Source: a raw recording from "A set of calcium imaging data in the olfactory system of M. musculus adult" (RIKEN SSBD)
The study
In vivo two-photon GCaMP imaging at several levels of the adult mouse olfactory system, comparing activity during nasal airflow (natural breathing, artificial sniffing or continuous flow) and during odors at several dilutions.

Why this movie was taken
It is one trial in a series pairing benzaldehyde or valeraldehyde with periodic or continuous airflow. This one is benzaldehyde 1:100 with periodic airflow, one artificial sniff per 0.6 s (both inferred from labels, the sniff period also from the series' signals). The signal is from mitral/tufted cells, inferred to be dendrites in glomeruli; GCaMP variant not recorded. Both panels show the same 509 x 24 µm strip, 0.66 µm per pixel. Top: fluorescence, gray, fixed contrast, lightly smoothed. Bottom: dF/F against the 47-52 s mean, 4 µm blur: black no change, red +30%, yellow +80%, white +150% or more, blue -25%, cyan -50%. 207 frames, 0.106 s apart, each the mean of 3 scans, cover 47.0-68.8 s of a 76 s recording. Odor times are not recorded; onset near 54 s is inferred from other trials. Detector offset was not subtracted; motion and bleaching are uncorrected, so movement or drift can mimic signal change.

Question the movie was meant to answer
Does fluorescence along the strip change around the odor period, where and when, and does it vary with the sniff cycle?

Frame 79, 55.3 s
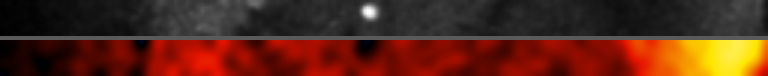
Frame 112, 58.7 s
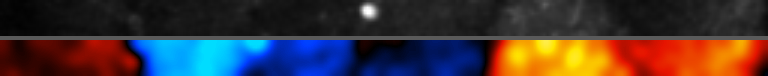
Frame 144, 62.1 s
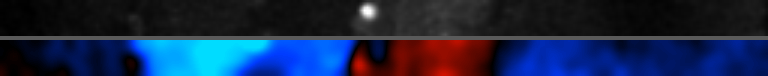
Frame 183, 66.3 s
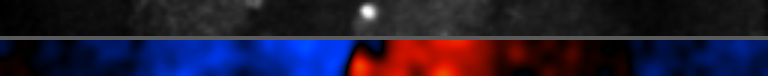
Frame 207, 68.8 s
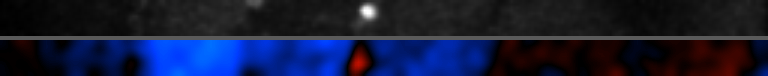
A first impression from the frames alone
Tufts that barely follow odorless sniffs gain a sniff-locked rhythm after odor, following a silent gap. Seen: the kymograph shows only faint, irregular change (about ±3%) before odor, strong bursts during it, about 2 s below the mean, then bursts that grow from about 63 s to about +40% and continue past 68 s. The growth happens while the glomerulus beyond the cell body is declining, so the two have different clocks. Falling residual odor alone would predict shrinking bursts, not growing ones. Inference: odor exposure may have unmasked airflow drive through sensory sensitization, reduced inhibition or recovery from adaptation, with residual odor as input.

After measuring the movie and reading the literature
Sniff rhythm grows after benzaldehyde in one glomerulus
In both benzaldehyde trials with artificial sniffs, a patch of mouse smell-relay dendrites went quiet for about two seconds after the odor and then pulsed with each sniff four to five times more strongly than before; leftover odor is the likeliest cause but was not measured.

What cannot be tested comes first: no odor or airflow trace, blank trial or sensory-axon recording is available. The cause stays inferred, from one field.

The strip crosses six patches of mitral/tufted dendrites, G0 to G5. What is seen in G4 holds in 2 of 2 benzaldehyde-periodic trials. G4 follows clean-air sniffs weakly (about 4%), is driven to +135%, falls to -13% at 61-62.4 s, then bursts again with a locked amplitude near 19%, a 4.3- to 5.2-fold increase. Bursts reach +31-41% by 64-66 s and then level off. The strong rhythm is absent in 0 of 2 valeraldehyde-periodic trials showing it and 0 of 2 continuous-flow trials showing it. Benzaldehyde under continuous flow drives G4 about equally well yet leaves only a slow 12% rise. Spill from G3 is excluded, because G3 swings about 100% just after odor while G4 swings 6%. Motion is small. Averaging, display and excerpting could not create the difference between trials.

Timing adds to this. After benzaldehyde the sniff phase shifts in 5 of 6 glomeruli in both trials: about a quarter cycle in G1, 0.4 cycle in G2 and G3, a fifth in G4 and G5, none in G0. After valeraldehyde shifts are 40 ms or less, though some are not zero. No single clock error explains such unequal shifts. Subtracting the baseline rhythm leaves a component at a similar phase in G1-G5, but this assumes linear addition. G3 is largest at about 62-63 s, G4 at about 65-66 s, and G1 is still growing near 68 s.

The first reader argued that falling residual odor predicts shrinking bursts. That does not follow if the glomerulus is recovering from depression or inhibition (inference). Residual benzaldehyde delivered by each airflow pulse during recovery is my preferred account, about 55%. Against it: G5, strongly driven by odor, ends with a smaller rhythm; G3 stays below baseline under continuous flow; G4's late phase differs from its odor phase. Disinhibition without odor remains open and may explain the small valeraldehyde increase, which is clear in one trial and marginal in the other.

The nearest opened paper, PMC6597857, attributes small transients right after odor to incomplete clearance. PMC13066794 reports long OFF patterns. What is left as new is the silent gap with growth, the staggered return and the phase shift. The probable source, Iwata et al. 2017, could not be opened, so even these may be in print. I call this a reproducible new case of a known kind; measuring odor at the nose would decide it.

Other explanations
1. Unmasked airflow drive or disinhibition without odor (about 20%). For: G4 has a clean-air rhythm; it increases after valeraldehyde, which barely drives G4, in 2 of 2 trials (clear in 86; marginal in 87, where intervals nearly touch), with little phase change (20-39 ms); tonic rises under continuous flow. Against: after benzaldehyde G4 shifts by 101-115 ms, so it is not only amplification of the same drive.

2. Intrinsic OFF or 'afterimage' dynamics (about 10%). For: persistent post-odor activity in mitral/tufted dendrites is published. Against: those OFF patterns are inverted relative to ON, whereas G4 and G3 are excited in both; absence of rhythm under continuous flow shows the bursts need airflow pulses.

3. Delivery artefact, such as altered airflow or pulse timing after valve switching (about 12%). For: several glomeruli converge on one phase; no airflow trace exists. Against: one clock shift cannot give 0, -150, +250, -245 and +105 ms together; valeraldehyde trials show at most 40 ms. A benzaldehyde-line leak would fall under the best explanation.

4. Motion, spill, scaling or spliced frames (under 3%).

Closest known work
Nearest: PMC6597857 (eNeuro 2019; passages opened). Artificial inhalation with two-photon GCaMP imaging of mitral/tufted cells. It says small transients right after odor likely reflect incomplete clearance in front of or inside the nose. Same: post-odor inhalation-linked transients. Left as new: a silent gap followed by growth, staggered re-emergence, and a changed sniff phase; none is in the passages read.

PMC13066794 (iScience 2026; passages opened): persistent OFF patterns in mitral/tufted glomerular dendrites, anticorrelated with ON. Same: signal and long post-odor activity. Different: inverted pattern; no sniff-locked analysis in the passages read.

PMC13116878 (2026; passages opened): cites airflow-driven responses in about 50% of glomeruli. Different: not post-odor.

PMC6397952 and PMC4672005: abstracts/openings only. PMC5719977: searched for offset and rebound words, no match.

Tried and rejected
Rejected: spill from G3, lateral motion, color decoding, an absent clean-air rhythm (it is small but present), and buildup between the two benzaldehyde trials. The sine fit finds 0.1-0.5% at baseline under continuous flow, so it separates silence from weak rhythm.

Corrected after rechecking: I had called the G1 shift half a cycle. It is about a quarter (150-180 ms); G2 and G3 shift about 0.4 cycle. I had said G5 drifts back to its own phase; it ends 75-133 ms away.

Sensitivity: absolute shifts move about 47 ms per 0.005 Hz error in the assumed 1.672 Hz. Differences between glomeruli do not depend on it, and valeraldehyde trials come out near zero at that value.

Averaging: three-scan averaging gives about 5.6 frames per sniff, enough for phase fits but hiding fast waveform detail. A faster rhythm could alias, but continuous-flow trials show none. The fixed baseline cannot shift phase. The excerpt ends at 68.8 s, so the duration is unknown.

Not testable: odor concentration, sensory-axon input, 69-76 s, blank trials, other animals.

